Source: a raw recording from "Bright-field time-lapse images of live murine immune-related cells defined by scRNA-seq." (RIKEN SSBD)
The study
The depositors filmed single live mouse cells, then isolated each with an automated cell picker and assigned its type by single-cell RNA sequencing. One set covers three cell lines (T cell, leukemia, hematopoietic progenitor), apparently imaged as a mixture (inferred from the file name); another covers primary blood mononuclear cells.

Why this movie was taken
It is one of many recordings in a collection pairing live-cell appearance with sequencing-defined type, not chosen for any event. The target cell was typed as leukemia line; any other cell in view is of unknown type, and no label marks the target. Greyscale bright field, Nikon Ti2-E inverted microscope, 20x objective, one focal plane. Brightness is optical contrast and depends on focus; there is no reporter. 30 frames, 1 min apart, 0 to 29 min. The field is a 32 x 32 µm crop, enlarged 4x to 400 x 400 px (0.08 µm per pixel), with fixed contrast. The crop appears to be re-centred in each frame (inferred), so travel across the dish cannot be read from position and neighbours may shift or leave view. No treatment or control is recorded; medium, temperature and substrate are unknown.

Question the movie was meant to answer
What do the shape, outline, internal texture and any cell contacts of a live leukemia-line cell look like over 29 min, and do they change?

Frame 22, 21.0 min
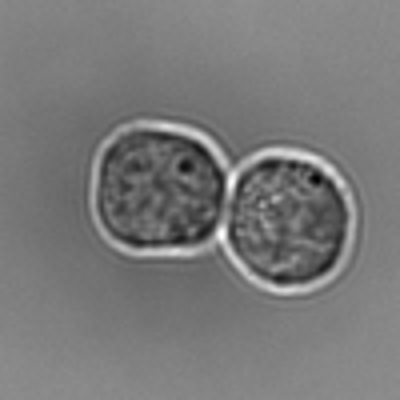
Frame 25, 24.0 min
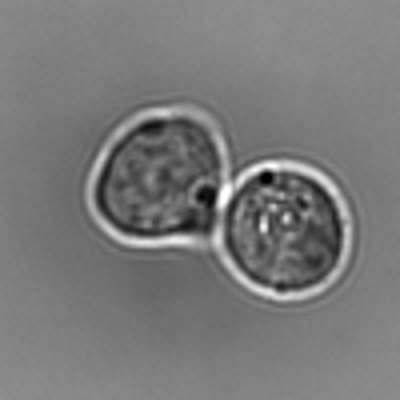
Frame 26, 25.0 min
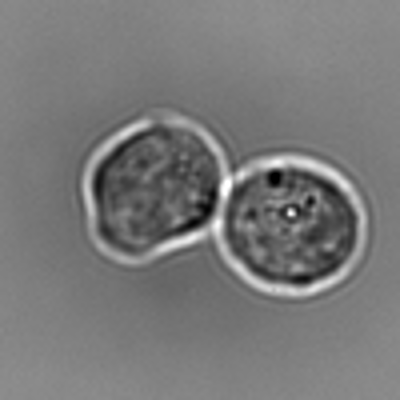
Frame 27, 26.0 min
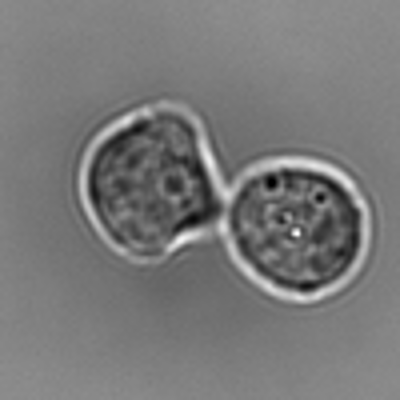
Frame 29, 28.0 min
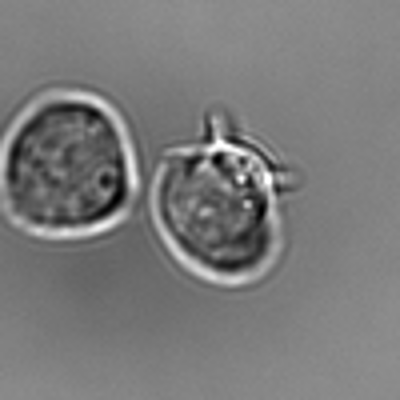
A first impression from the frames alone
A stable contact shrinks for several minutes, opens within one frame, and a contact is present again one minute later. The frames show a contact of about 5 to 6 µm for 20 min. It then shortens from 21 min, becomes a blurred neck at 26 to 27 min, and gives way to a medium-filled gap at 28 min. At 29 min the cell with the ringed inclusion abuts a granular neighbour again. Contact size is known to reflect the balance of cortical tension and adhesion, so gradual unloading followed by failure is reasonable. The quick re-formation is unexplained: it could be an unresolved tether, re-adhesion of sticky surfaces, convection, or a different neighbour. If it is the same pair, a slow-loss, fast-regain asymmetry in suspension-type blood cells would be worth measuring.

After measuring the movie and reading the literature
Paired blood cells part briefly, then touch again
In one filmed pair, two blood-line cells pressed together for over 20 minutes slowly lost contact, showed a gap of about two micrometres in a single picture, and touched again a minute later, while hardly moving across the background.

What could not be tested comes first. One focal plane at one-minute sampling cannot show that the membranes fully parted, nor what drove the loss, and this is 1 event in 1 pair. None of 5 other movies holds a comparable pair.

The pair is two round, equal-sized cells; which one was typed as leukemia is not recorded. Their contact is steady at 7.7 ± 0.3 µm for frames 1-20, then shrinks from 22 min to 4.3 and 3.6 µm at 26 and 27 min. At 28 min two halos stand apart with a dark trough between them in 7 of 7 rows, peaks 1.7 µm apart at the closest. At 29 min one bright interface is back. The observation is confirmed as an in-plane event.

Cropping could have misled here. The crop is re-centred and jumped in the last two frames, making the cells seem to leap 15 µm. Registering the background shading removes this: the shifts close a triangle, and two half-fields agree within 0.3 µm. The cells then move about 2 µm or less per minute. This assumes that the shading does not travel with a stage move. The crop cannot create the gap, because both cells lie in the same frame; no frames were averaged, though enlargement and optical halos blur distances below a micrometre.

The right neighbour is probably the same cell: it is about 2 µm from its former place, and about 9 µm of field to its right was empty a minute earlier. Against this, its outline is cut, its texture differs and its upper edge sits 1.2-2.2 µm higher.

The left cell's outline departs from a circle from 19 min, about 3 min before the contact declines; 7 of 9 late frames exceed all 19 early ones. But at 26 min it is smooth again while the contact is short, and the right cell exceeds its early range in only 1 of 9 frames before its spikes at 28 min. So left-cell shape change is a plausible driver, not a shown one. Leukemia-line cells in 3 of 3 other movies change shape strongly without an equal-sized partner.

A tether too thin to see and recently divided sisters remain open. The nearest known result is the long attachment after division and later detachment of myeloma cells. What is left as new is a one-minute trace of one pair. The proposed slow-loss, fast-regain asymmetry is not supported, since closing about 2 µm takes little movement. The record does not report this, and the source paper was not found. Interest is low.

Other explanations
1. A tether or out-of-plane contact persists at 28 min. For: frames 27-28 end in a blurred neck; leukocyte tethers are about 200 nm wide and below plain bright-field resolution. Against: no strand in the trough in 7 of 7 rows, which cannot exclude one that thin. About 45%; compatible with the main account.
2. Sister cells finishing separation. For: matched areas (about 114 and 113 µm² by the outer outline), flat contact, late neck; size per cell about 93 µm² against medians of 95, 113 and 130 in three leukemia movies. Against: no division or midbody seen; the progenitor cell is also 90 µm², so size does not discriminate. Sister origin about 40%; neck as cytokinetic bridge about 15%.
3. A third cell replaces the neighbour. For: cut outline, different texture, higher upper edge. Against: position and empty field in frame 29. About 10%.
4. Crop artefact. It produces the apparent 15 µm leaps, but not the gap, since both cells and the gap are in one frame. About 3% for the gap.
5. Convection or plate disturbance. Against: displacements of about 2 µm per minute or less. The shading may be camera-fixed, so a stage move is not formally excluded. About 7%.
6. Injury of the right cell (spikes and bright granules at 28 min). Living leukemia-line cells in the other movies also show protrusions, but the cell cannot be followed further. About 8%.

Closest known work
Nearest: PMC11057410 (opened passages). Human INA-6 myeloma cells stay attached long after cytokinesis (55% rising to over 75% of homotypic interactions); single cells later detach from homotypic aggregates, and daughters can re-adhere to stroma. Same: persistent, then lost, homotypic contact in a blood-cancer line. Differs: human, on stroma, 15-min frames. Left as new: only a one-minute contact-length trace of one mouse pair with one opening and one re-contact.
PMC8230032 (opened passages): leukocyte tethers about 200 nm wide and up to 20 µm long, able to retract. Supports rival 1; those are pulled by force or flow.
PMC5823655 (opened passages): fibroblast daughters stay linked in suspension and traction can rupture the bridge. Bears on rival 2; hours, different cell type.
PMC12935997 (opened passages): label-free contact boundaries are ambiguous and tracking can swap identities. A caution for this file.
PMC9803321, PMC6481720 (not opened, abstracts): doublet mechanics; not spontaneous blood-cell pairs.

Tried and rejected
Claim that both cells became restless before the loss: rejected for the right cell (1 of 9 late frames above its early maximum). Contact by a faulty structuring element returned zero in all frames; replaced in a check, where the same method recovers the visible early contact. Mask contact length in frame 29 rejected, because halos merge. The first 29->30 registration hit its search limit and was widened, then repeated by half-field. Whole-cell solidity and eccentricity did not show a clear late change; the free-arc circle residual was used instead, chosen after seeing the frames, so it is exploratory. Other movies' residuals (leukemia medians 0.93-1.78, progenitor 0.40, T cell 0.33 µm) use the whole outline and are not comparable in size with the free-arc values. Bright granules could not identify the right cell, since they rearrange each minute.

